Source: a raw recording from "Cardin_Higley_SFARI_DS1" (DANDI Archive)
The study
MeCP2 regulates gene expression; its loss causes Rett syndrome and its excess MECP2 duplication syndrome. The collection was made to compare large-scale neocortical activity in awake, head-fixed control, MeCP2 knock-down and MeCP2 overexpression mice.

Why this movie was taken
It is one recording of many, not chosen for its content: male mouse 101, CRISPR MeCP2 knock-down. Dorsal neocortex, both hemispheres from above; GCaMP (470 nm excitation) brightens with pooled activity of many cells per pixel; blood-flow corrected by the authors. Left: fluorescence, fixed contrast, gamma 0.7. Right: dF/F against each pixel's clip mean, smoothed, -2.5% (black) to +3.2% (white); dim and noisy pixels damped. Midline and rear-vein changes are likely residual blood signal; mottling is noise. The clip is 0-59.7 s of a longer recording, 200 frames, 3 raw frames (10 Hz) averaged each, so 0.3 s apart; spatially subsampled and enlarged. No motion or bleaching correction by the preparers; scale not recorded; view may be rotated or mirrored. No stimulus listed. Wheel speed (cm/s, 2 s means from 0 s): 7 22 3 3 5 29 33 27 30 31 26 25 24 8 11 3 2 7 19 26 17 18 13 6 23 13 11 13 3 8.

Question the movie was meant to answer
How does fluorescence across the dorsal cortex vary over the minute, where, and does it bear any relation to running speed?

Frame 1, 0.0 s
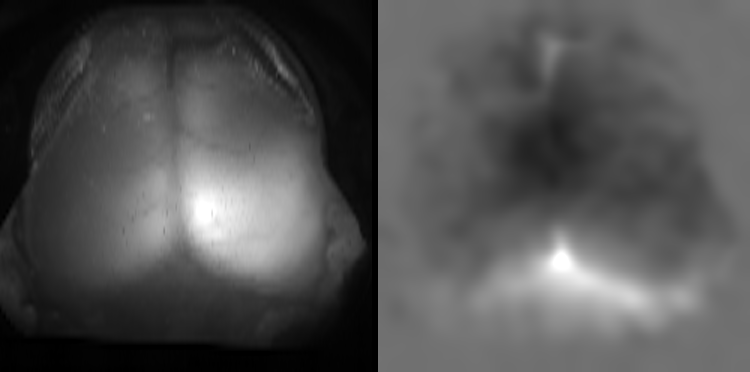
Neocortical neurons are the system here, filmed through the skull across both hemispheres of an awake mouse free to run on a wheel. When they fire, calcium enters and GCaMP brightens, so each pixel pools many cell bodies, dendrites and axons, weighted toward the superficial layers. In other mice, locomotion and arousal bring acetylcholine, noradrenaline and thalamic drive that shift activity across much of the cortex, while callosal and shared subcortical inputs keep the two hemispheres in step. MeCP2 binds methylated DNA and tunes expression of many neuronal genes, so knocking it down could alter this state-dependent activity, though one animal without a control cannot show that.

At the start, most of the cortex sits below its own average for the minute. The deepest deficit spans the midline in medial cortex, probably medial motor to anterior retrosplenial areas, and milder dimming reaches laterally in both hemispheres. The mouse is moving slowly (7 cm/s), which would fit a lower-arousal state, but a single frame cannot link the two. The strong signal at the rear venous confluence and along the transverse sinus is probably residual blood signal, not firing. The brighter posterior cortex of one hemisphere in raw fluorescence probably reflects uneven GCaMP expression or illumination, not greater activity.

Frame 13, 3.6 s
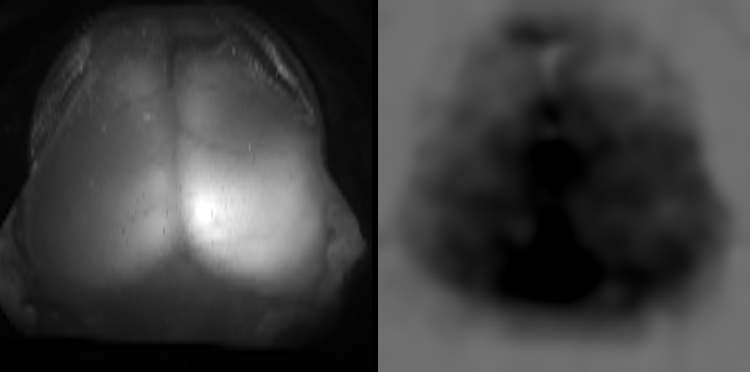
Both hemispheres swing together between low and near-average activity within a couple of seconds, a pattern that probably reflects shared thalamic, neuromodulatory or callosal drive rather than local processing. The cortex dims further by 0.6 s, stays low to 1.2 s, then jumps to about its minute average by 1.5-1.8 s and briefly exceeds it in posterior areas, probably visual and retrosplenial, around 2.4 s. By 3.0 s it falls again, and by 3.6 s most of the cortex is well below average (about -1.4%), least so frontally and far laterally.

The venous confluence moves the same way, strongly positive with the recovery and strongly negative with the last fall, so blood signal that the correction missed probably adds to the posterior and midline swings. The broad lateral dimming is more likely to include a real drop in neuronal calcium.

Running averages 22 cm/s over 2-4 s, yet this span holds both the brief rise and the deepest dip. That weakens my earlier link between low signal and slow movement: here the cortex varies faster than the 2 s speed averages can resolve.

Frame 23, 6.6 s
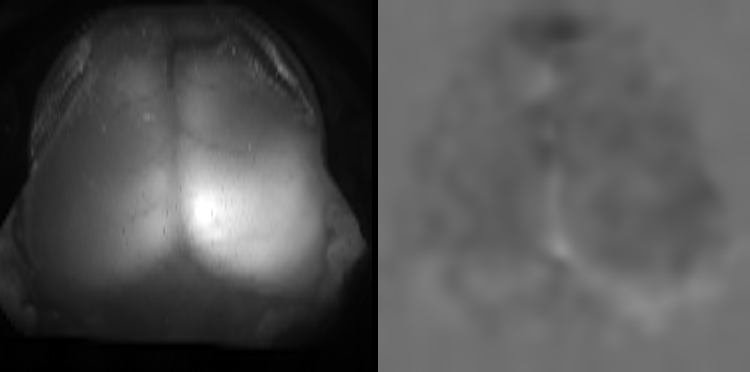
Cortical neurons in both hemispheres stay below their average for the minute in one low spell of about three seconds, relieved only in part. The cortex recovers about half way by 4.2 s, is dimmer again from 4.5 s, reaches a second trough at 6.0 s as deep as the one at 3.6 s, then returns close to average by 6.6 s. At 6.0 s the loss is deepest in medial and central areas, probably motor to parietal and somatosensory, and stronger in the hemisphere with brighter raw signal. The dark confluence is smaller than at 3.6 s, but it and the anterior midline sinus are still well below their averages (almost -2%), so blood signal may deepen the medial loss; the lateral part is better evidence for a pause in firing. The hemispheres share timing but not depth.

A frontomedial patch in the other hemisphere brightens briefly at 4.5 s, perhaps secondary motor cortex, but it lies beside the sinus and a vessel could produce it.

The mouse has slowed to about 3 cm/s, which fits the low activity. Recovery begins without a rise in the 2 s speed average, so running alone does not set these swings.

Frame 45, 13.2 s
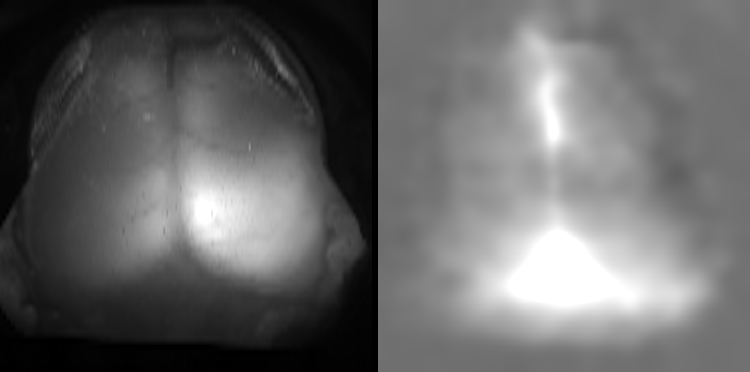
Cortical neurons in both hemispheres leave a long low state as the mouse starts to run. Most cortex is about 1% below its minute average from 7.5 to 9.3 s, from medial motor areas into the lateral and posterior cortex of the hemisphere with brighter raw signal, while the mouse averages 3-5 cm/s. It then rebounds within about half a second, to average by 9.9 s and slightly above, mainly frontomedially, by 10.2 s. Reduced firing is plausible in the trough, above all laterally: the confluence is mildly positive until 8.7 s, but the anterior midline sinus is strongly negative (about -2%), so venous signal probably deepens the medial loss.

Speed averages 29-33 cm/s from 10 s, so the rebound falls at running onset and arousal or motor drive could cause it. The cortex dims again at 11.1 s, mainly frontomedially, so running does not hold it steady, yet it stays clearly higher than before the run.

By 13.2 s the midline sinus and venous confluence dominate while most lateral cortex is only near or slightly above average. Running-related blood changes probably escape the correction here. In GFP mice, whose fluorescence does not follow firing, locomotion onset alone raises the signal across dorsal cortex (PMC12119086).

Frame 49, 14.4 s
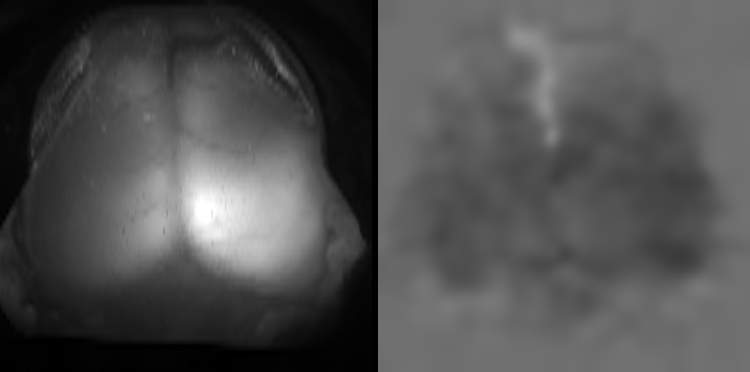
Cortical neurons in both hemispheres slip into another shared, modest low state (about -0.5%) while the mouse is still running fast (33 cm/s over 12-14 s, 27 cm/s over 14-16 s). Most lateral cortex stays near or slightly above its minute average until 13.8 s, dips slightly at 14.1 s, then falls widely by 14.4 s. The loss is deepest in lateral, central and posterior areas, probably somatosensory and visual, and mildest frontally. Its bilateral spread fits withdrawal of a shared thalamic or neuromodulatory drive, though the cause is a guess. This further weakens any simple rule that running holds cortical activity high.

The venous confluence shrinks from 13.5 s but is still strongly positive at 14.1 s, then drops below its average in the same 0.3 s as the cortex, while the anterior midline sinus stays slightly positive. That probably reflects changing blood signal. Because confluence and cortex fall together, some of the abrupt cortical drop could share that origin, but the far lateral dimming is harder to explain by spillover from the vein.

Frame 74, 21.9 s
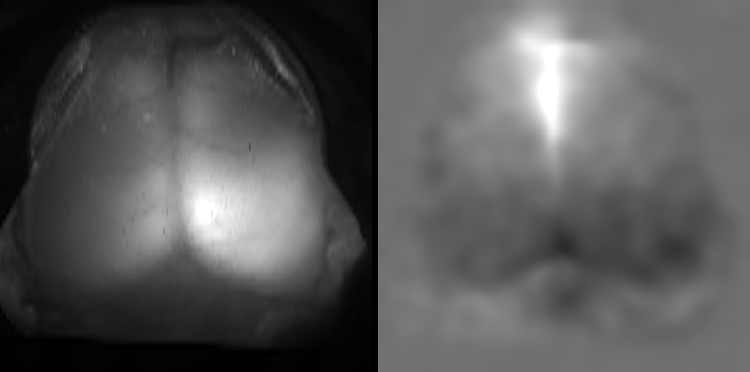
Cortical neurons in both hemispheres keep moving between below-average and near-average activity while the mouse runs steadily at 26-31 cm/s. The cortex sinks further to 14.7 s, recovers to about its minute average by 15.9 s and holds there to 16.8 s, is broadly low again at 18.0 s, recovers only partly by 19.5 s and dips once more at 20.4 s. Fluctuation under nearly constant speed strengthens the view that running does not set these swings; shared thalamic or neuromodulatory drive is a plausible cause.

A front-to-back split appears at 19.2 s and again from 21.0 to 21.9 s: frontal, probably motor, cortex is slightly to clearly above average, while posterior, probably visual and retrosplenial, cortex stays below in both hemispheres. This could reflect different regional firing during running, but the anterior midline sinus is now at its strongest and its halo spreads into medial frontal cortex. The venous confluence is also darkest at 14.7, 18.0 and 20.7 s, so residual blood signal probably exaggerates the medial changes. The lateral posterior deficit is the better candidate for reduced neuronal calcium.

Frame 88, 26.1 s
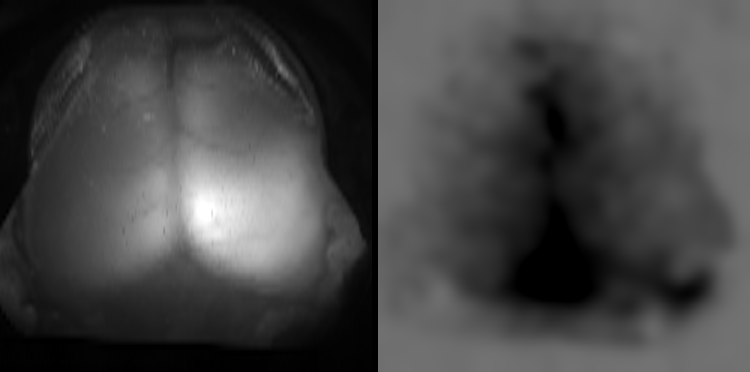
Cortical neurons in both hemispheres probably pass through another brief low state, confined to central and posterior areas at first. The posterior deficit of 21.9 s deepens and reaches central cortex by 22.5 s, when frontal cortex is still slightly above average, then gives way to average or slightly raised signal everywhere by 23.4 s. The front-to-back split therefore persists through this dip; it has recurred during the run, though the bright anterior sinus beside frontal cortex probably exaggerates it. Speed stays at 24-26 cm/s throughout.

At 25.5 s, the hemisphere with brighter raw signal dims across central and lateral posterior cortex while the other stays near average. The venous confluence is strongly positive then, so a drop in local firing is plausible.

By 25.8 s both hemispheres are low, and the midline sinus and confluence have flipped from positive to deeply negative within 0.3 s, staying dark at 26.1 s. That is fast for a venous volume change, but surface detail in the raw fluorescence does not visibly shift, so the origin is unsettled; brain movement in depth remains possible. The fall comes just as mean speed drops from 24 to 8 cm/s; slowing could change blood signal or lower arousal, and only the milder lateral dimming is a reasonable candidate for reduced firing.

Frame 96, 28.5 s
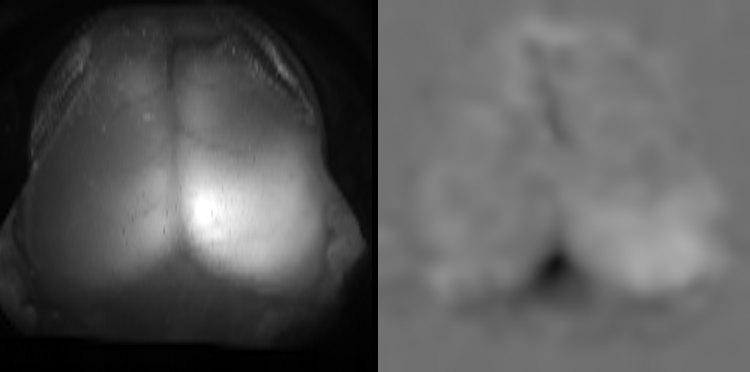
Cortical neurons in both hemispheres climb out of the low state in two steps, ending slightly above their minute average while the mouse is still slow (8 cm/s over 26-28 s, 11 cm/s over 28-30 s). Most cortex recovers partly by 26.4 s, dips again at 27.0-27.3 s, then rises through 27.6 s to slightly positive by 28.2 s. This weakens my suggestion that slowing lowered arousal and activity: if it did, the effect was brief.

At 28.5 s, posterior cortex, probably visual, brightens in the hemisphere with brighter raw signal, with a weaker counterpart opposite. The confluence is negative then, so venous signal of the same sign cannot explain it, and local firing is plausible. However, that hemisphere's rear edge, dark since 26.1 s, lifts in the same 0.3 s, so a non-neuronal change along the rear vein may contribute.

The confluence recovers only partly at 26.4 s and is deeply dark again by 27.0 s, in step with the cortical dip, so part of that dip may be blood signal. A frontal-pole patch that comes and goes is probably not firing either.

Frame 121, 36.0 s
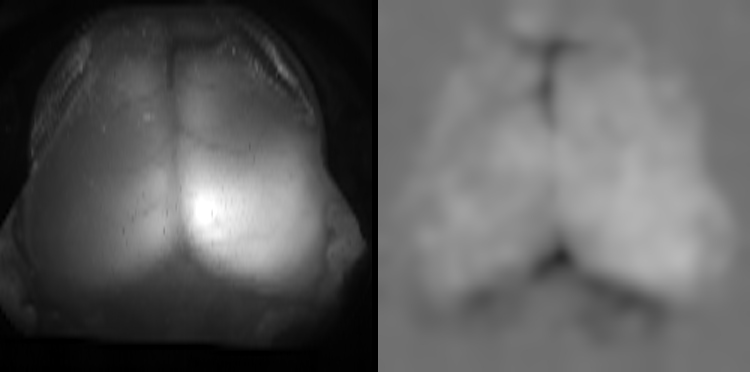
Cortical neurons across both hemispheres go from mild, brief low states to the strongest, broadest activation so far. The rise at 28.5 s fades: most cortex is slightly low at 29.7 s, back at average by 30.0-30.3 s, and slightly low again at 30.9-31.5 s. These dips are shallow (about -0.3%) and scarcely reach far lateral cortex, so they are weak evidence of reduced firing. Activity then returns to slightly above average by 32.4 s, while the mouse is almost still (2-3 cm/s).

From 34.5 to 34.8 s frontal, lateral and posterior cortex all brighten, most at the midline, probably near medial motor or anterior retrosplenial cortex. The confluence and anterior sinus rise with it, but the confluence stays below its neighbours, so venous spillover is a poor explanation for the lateral rise, although the midline peak may include sinus signal. The increase falls back by 35.7 s and partly returns at 36.0 s, more in the hemisphere with brighter raw signal, while both vessels are negative.

Speed averages 7 cm/s over 34-36 s and 19 cm/s over 36-38 s. Arousal or motor preparation around running onset could recruit cortex this widely, but the 2 s averages cannot show which came first.

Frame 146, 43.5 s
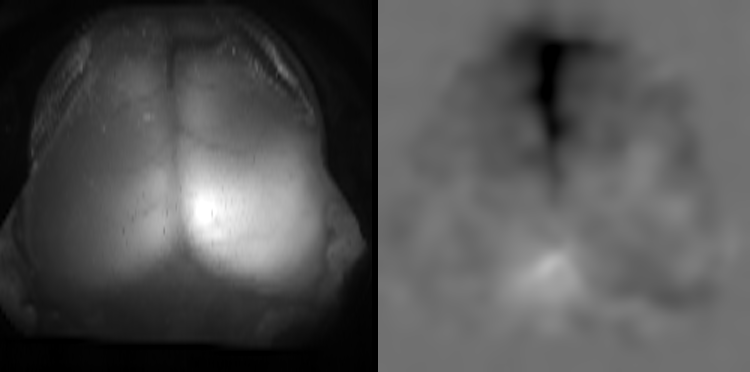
Cortical neurons in both hemispheres probably stay in a raised, fluctuating state for most of this running bout, then lose it frontally. Most cortex is at or above its minute average from 36.0 to 42.9 s, weaker at 37.2 and 39.6 s, with a broad rebound at 37.8-38.7 s centred near medial motor or anterior retrosplenial cortex. The confluence is no brighter than neighbouring cortex at 38.4 s, so shared firing is plausible. Cholinergic or noradrenergic arousal around running could sustain it, as in other mice. At 40.5 s frontal and medial cortex dip sharply around a very dark anterior sinus.

The huge posterior rise from 40.8 to 42.9 s, with peaks at 41.1 and 42.6 s, is probably mostly not firing: it saturates over the confluence and extends behind the cortex. The anterior sinus is negative meanwhile, so regional blood changes fit better than one uniform volume change. Milder lateral brightening may still be neuronal.

By 43.5 s frontal cortex falls about 1% below average, most beside the deeply negative sinus, while lateral and posterior cortex are near average. Speed averages 19, 26, 17 and 18 cm/s from 36 to 44 s, so the raised state accompanies running here, but its end needs no stop. Its mean lies about 0.7% above the slow spell before it, the same step as in the earlier, faster bout; only the starting level is higher.

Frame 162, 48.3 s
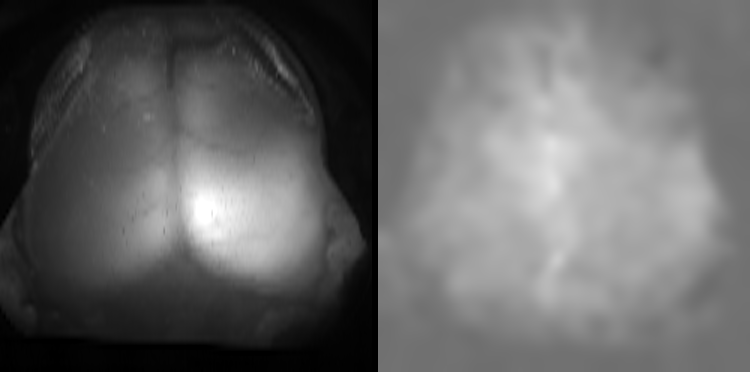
Cortical neurons in both hemispheres recover, fall and rise again within five seconds, so the frontal dip at 43.5 s was brief and activity had not ended with it. Most cortex is slightly above its minute average by 45.0 s and broadly raised by 45.9 s, including lateral and posterior, probably somatosensory and visual, areas. The confluence is still slightly negative then, so shared firing is a plausible source.

By 46.8 s frontal and medial cortex are low, and they stay low at 47.4 s while the midline sinus and confluence are deeply negative. Lateral cortex only falls back to about its average, so neurons there lose the earlier rise rather than fall silent. Mean speed falls from 13 to 6 cm/s at about this time, much as at 26.1 s, so low running speed may change blood signal and deepen the medial loss.

From 47.7 s the cortex climbs, and at 48.3 s nearly all dorsal cortex brightens, most medially, as mean speed rises from 6 to 23 cm/s. Together with 34.8 s, this fits arousal or motor drive around running onset, though the simultaneous vessel reversal inflates the midline and the averages cannot set the order.

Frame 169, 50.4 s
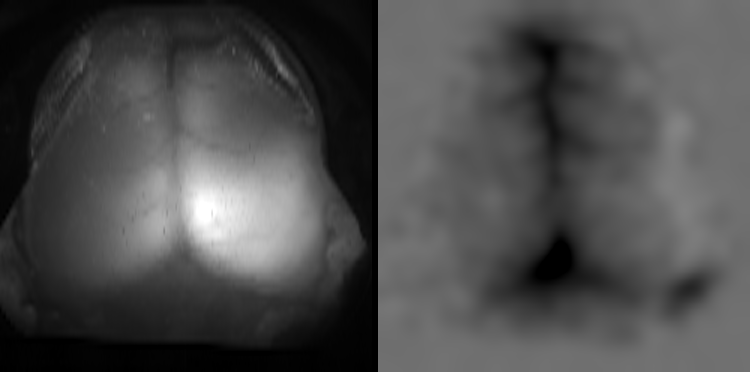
Cortical neurons in both hemispheres probably stay raised for about 1.5 s as the mouse runs (23 cm/s over 48-50 s), then lose that activity. The best evidence is at 48.9 s: the confluence is less bright than posterior cortex, yet most cortex is still raised, most strongly in posterolateral, probably visual, areas of the hemisphere with brighter raw signal. Shared firing is plausible there. The saturated confluence at 49.2-49.5 s is probably not firing, since it flares and shrinks while lateral cortex changes little.

Most cortex falls to about average or slightly above by 50.1 s, with lateral cortex of the brighter hemisphere still clearly raised. At 50.4 s the sinus and confluence turn deeply negative, with dark side branches reaching into medial cortex like draining veins, so blood signal dominates. A lateral strip of the brighter hemisphere stays slightly above average, so neurons did not fall silent uniformly. Mean speed drops to 13 cm/s over 50-52 s. Joint darkening of both vessels accompanied slowing at 26.1 and 47.4 s, but it also came at 31.5 and 33.0 s with the mouse nearly still, so it goes with slower running more than with the act of slowing.

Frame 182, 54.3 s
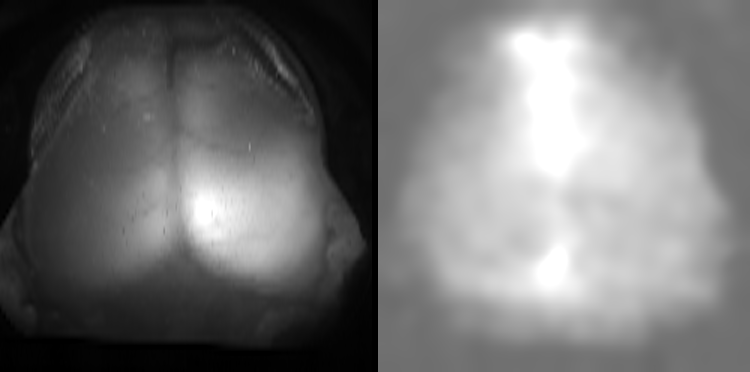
Cortical neurons in both hemispheres probably climb out of a low state into a very broad activation, though blood signal inflates its size. Most cortex is low at 50.7-51.0 s and near its minute average by 51.3 s. By 52.2 s it is modestly raised, most in lateral posterior, probably visual, cortex of the hemisphere with brighter raw signal. The confluence is still negative then, so local firing is plausible, as it was in this region at 28.5 and 48.9 s.

That rise is gone by 52.5 s, when the cortex dips just below average with the confluence, and it returns in part by 53.7 s. Between 54.0 and 54.3 s nearly all dorsal cortex brightens strongly, far laterally too, the largest jump so far, which fits a shared arousal or thalamic drive. However, the sinus and confluence saturate together and the signal extends behind the cortex, so blood signal clearly contributes.

Speed averages 13, 11 and 13 cm/s from 50 to 56 s, so this surge weakens the link I drew between broad activation and running onset, unless a brief acceleration is hidden in the averages.

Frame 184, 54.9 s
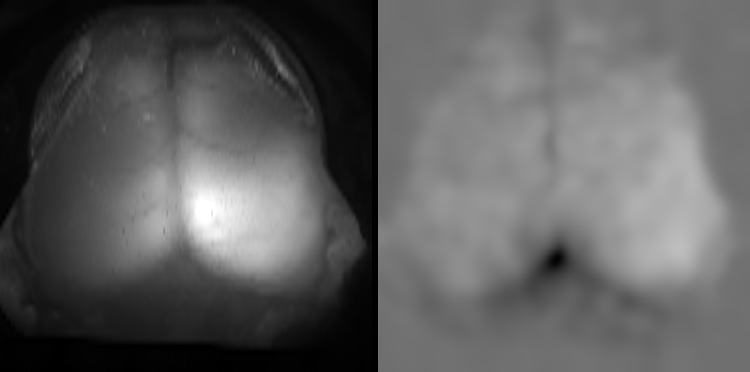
Cortical neurons in both hemispheres probably remain active after the surge at 54.3 s, at a lower level, while its midline peak collapses. At 54.6 s the sinus signal has shrunk to a narrow bright remnant and the confluence is less bright than the cortex around it, yet lateral and posterior cortex on both sides stays clearly raised. That makes a bilateral rise in neuronal calcium more convincing than the saturated frame did, and suggests that the medial peak was mostly blood signal.

By 54.9 s the confluence is clearly negative and most cortex is only modestly raised, strongest in lateral and posterolateral, probably somatosensory and visual, areas of the hemisphere with brighter raw signal. Firing may persist there longer. However, lateral cortex of this hemisphere has swung about 1.7 times as far as its counterpart so far, in dips as well as rises, so its stronger rise here is mostly a difference in signal size, as uneven expression or damping of dim areas would give. Mean speed is 13 cm/s over 54-56 s, too coarse to explain the decline.

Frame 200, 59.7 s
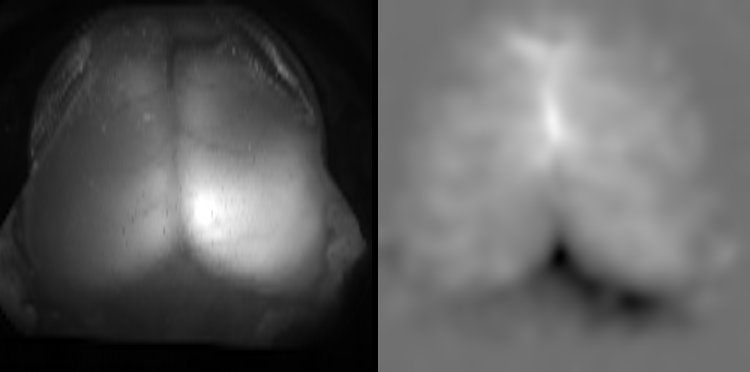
Cortical neurons in both hemispheres probably pass through one more active, low and active sequence as the mouse nearly stops and then moves slowly. Activity rises at 55.8 s and peaks at 56.1 s, favouring posteriorly the hemisphere with dimmer raw signal, a reversal of the asymmetry of 54.9 s, while sinus and confluence saturate. By 56.4 s the confluence is slightly negative, yet frontal and lateral cortex stay raised on both sides, so shared firing is plausible there, least securely beside the still bright sinus. The dark posterolateral crescent in the other hemisphere hugs its rear edge and is probably not neuronal.

Most cortex is near average by 56.7-57.3 s (3 cm/s over 56-58 s), slightly raised at 57.6 s and frontally low at 58.2-58.8 s, while medial parietal or retrosplenial cortex is slightly raised at 58.8 s. By 59.7 s most cortex is raised again, with speed averaging only 8 cm/s. The confluence is dark then but the anterior sinus bright, so the two vessels do not always move together.

Over the minute, cortex-wide swings lasting a second or two are as large at low speed as at high speed. Slower changes do follow running: once the gradual rise over the minute is allowed for, medial and frontal cortex are brighter in faster 2 s spans, far lateral cortex scarcely. The midline sinus follows speed even more closely, so that link may be blood signal, and no MeCP2 effect can be judged from this animal alone.

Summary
Neocortical neurons share thalamic, neuromodulatory and callosal inputs, which can raise or lower firing across both hemispheres together. Calcium entering active neurons brightens GCaMP, so each pixel reports a local population. In this mouse, most cortex swung between about -1.4% and +1.7% of its minute average, often within a second, and the hemispheres moved almost in unison (r about 0.96). A slow rise of more than 1% over the minute underlies the swings, so low states dominate the first half (0-1.2, 3.6-6.0, 7.5-9.3, 14.7, 18.0, 20.4 and 26.1 s) and high states the second. The cortex stepped up at about 9.6 s as running began, rose broadly at 34.8 s and stayed mostly raised until about 43 s. Further rises came at 45.9, 48.3-49.8, 54.3-54.6, 55.8-56.4 and 59.7 s, separated by mainly frontomedial lows at 43.5, 46.8-47.4 and 58.2-58.8 s and a broader one at 50.7 s. The sinus and confluence also changed abruptly, so residual blood signal distorts medial, frontal and posterior cortex. Surface detail did not visibly shift, so sideways brain movement is an unlikely main cause; movement in depth cannot be excluded. Bilateral lateral changes are the better evidence for firing.

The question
Fluorescence varies mainly as brief, bilateral swings over most dorsal cortex, with weaker regional and hemispheric differences. The largest changes lie at the midline and confluence and are probably mostly not neuronal (41.1, 42.6, 50.4 s).

Speed bears two different relations to it. The second-long swings are equally large at all speeds: cortex dips at 14.7 and 18.0 s during running at 27-31 cm/s and is raised at 54.6 and 59.7 s at 13 and 8 cm/s. On the scale of 2 s averages, raw whole-cortex signal hardly follows speed (r = 0.14), but with the slow rise removed a moderate link appears (0.47), strongest in medial (0.7) and frontal cortex (0.6) and weak far laterally (0.2). The anterior sinus follows speed best (0.77), and allowing for both vessels removes the positive cortical link, so running-related blood signal may explain it. In GFP mice, locomotion alone changes fluorescence across dorsal cortex (PMC12119086). Another minute from this mouse, with full stops, and one from a control mouse follow speed closely (0.86, 0.74); another knock-down mouse that ran almost throughout does not (0.09). These few recordings cannot reveal an MeCP2 effect.

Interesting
First, the two running bouts (10-26 and 36-44 s) sit at different absolute levels, but each lies about 0.7% above the slow spell before it. Running may therefore add a similar step to a drifting baseline. Confidence is moderate for the step, low that it is neuronal. Many bouts, full-rate wheel data, pupil tracking and a GFP control mouse would test it.

Second, swings continue at near-constant speed, suggesting shared internal drive; bilateral ongoing fluctuations, strongest near the midline, are known in other mice (PMC6510533). I am confident that they occur, less so that they are wholly neuronal. Simultaneous bilateral electrode recordings would separate firing from artefact; cholinergic or noradrenergic sensors would test the drive.

Third, the hemisphere with brighter raw signal rises more (28.5, 48.9, 54.9 s) but also falls more, laterally by about 1.7 times. Uneven expression or damping of dim areas explains most of this, so lateralised firing is unlikely to be the main cause. The one-sided dimming at 25.5 s is a better candidate. Comparison with the reflectance channel and visual mapping would test it.

